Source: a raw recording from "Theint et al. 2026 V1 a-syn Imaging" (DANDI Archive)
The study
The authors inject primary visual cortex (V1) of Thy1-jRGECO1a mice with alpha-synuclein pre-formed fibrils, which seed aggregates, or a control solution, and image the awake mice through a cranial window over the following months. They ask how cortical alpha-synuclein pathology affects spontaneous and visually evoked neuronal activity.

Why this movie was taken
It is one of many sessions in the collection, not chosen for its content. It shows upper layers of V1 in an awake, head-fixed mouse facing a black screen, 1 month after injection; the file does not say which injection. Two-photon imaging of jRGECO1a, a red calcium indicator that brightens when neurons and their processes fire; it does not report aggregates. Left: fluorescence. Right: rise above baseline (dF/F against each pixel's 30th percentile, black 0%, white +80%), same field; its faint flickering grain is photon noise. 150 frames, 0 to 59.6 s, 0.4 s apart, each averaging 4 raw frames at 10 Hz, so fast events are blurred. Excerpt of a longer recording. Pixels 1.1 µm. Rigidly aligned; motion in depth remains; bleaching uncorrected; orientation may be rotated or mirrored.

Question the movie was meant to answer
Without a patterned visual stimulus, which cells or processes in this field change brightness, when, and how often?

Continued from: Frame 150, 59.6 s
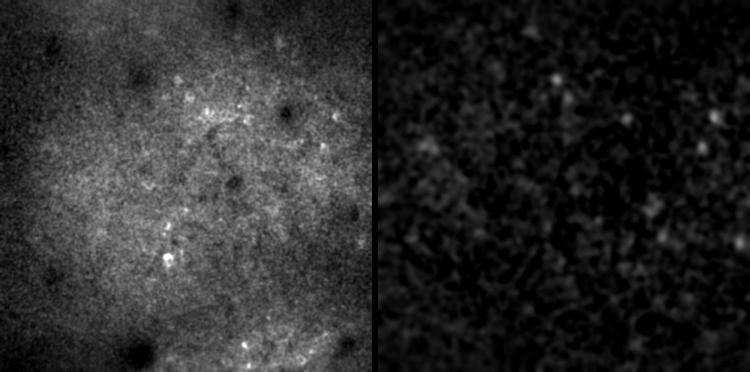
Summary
In this awake mouse's V1, pyramidal cells and their processes fire sparsely while diffuse neuropil calcium rises and falls; with no patterned stimulus, the drive is probably recurrent cortical input, thalamic input and arousal, none of which was recorded. Isolated events alternate with partly shared bursts from the start: the neuropil rises 10-15% above baseline at 2.8, 7.2-8.8, 11.6, 14.0, 22.4-22.8, 25.2-25.6, 28.4, 48.0, 53.2 and 54.4 s, often with staggered recruitment. Up to about 20 sites are active together at 8.8 s, twice what independent timing would give. Between 28.8 and 47.6 s shared rises are weak and strong events come mainly from single sites. Isolated events halve in about 0.4 s, as expected for this indicator; sites at 10.8-11.6, 14.0-14.8, 22.4-23.2 and 53.2-53.6 s lasted longer, probably through repeated firing. Brief near-silences came at 15.2, 31.6 and 49.2 s, and deeper ones at 44.4-46.4 and 55.2-56.8 s. In the deep ones the brightest structure loses up to a third of its contrast, so depth motion probably exaggerates them; the brief ones show no clear sign of it.

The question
Largely answered for this minute. About a hundred small sites, some ring-shaped and probably somata, rise by roughly 40% or more; more than half do so once, and about a fifth three times or more. The compact upper structure is the most repetitive, with nine clear events (strongest at 0.8, 27.2, 38.8, 41.6 and 57.6 s). One lower-cluster site has about eight (5.6, 22.8, 40.0, 45.6, 48.0, 48.8, 53.6 and 56.4 s). The body beside the upper dark gap is weakly or modestly active several times and very strong at 32.8 and 48.0 s. A side soma gives the largest event seen, at 53.2-53.6 s. Spike rates cannot be given, because 0.4 s averaging merges spikes and weak events are lost in noise. Injection effects cannot be judged.

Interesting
1. The compact upper structure tends to fire when the neuropil is low, whereas most sites are weakly positively related to it (correlation about -0.3 against a typical +0.1). It may be a cell or process out of step with the local population, or a structure entering focus with depth shifts. Its fast rise and decay favour firing. Confidence is low to moderate. Correlating it with the population over the full recording, with a structural marker for depth, would test this.

2. One lower-cluster site fires almost alone at 45.6 and 56.4 s, both while the brightest structure shows depth motion, yet it also fires in steady frames. The cell may be linked to movement; in other work, excitatory V1 cells respond less often to running in darkness than during visual stimulation, but some do (PMC5030095). Confidence is low. Running and pupil records would show it.

3. The brightest structure stays bright with little calcium change. It is about 12 µm wide, so it is probably a whole soma with high expression or raised resting calcium rather than one lysosome. In other work jRGECO1a accumulates in lysosomes, which are bright and unresponsive (PMC4846379). Confidence is low. Lifetime or spectral imaging, then lysosomal (LAMP1) staining of the same site, would distinguish these.

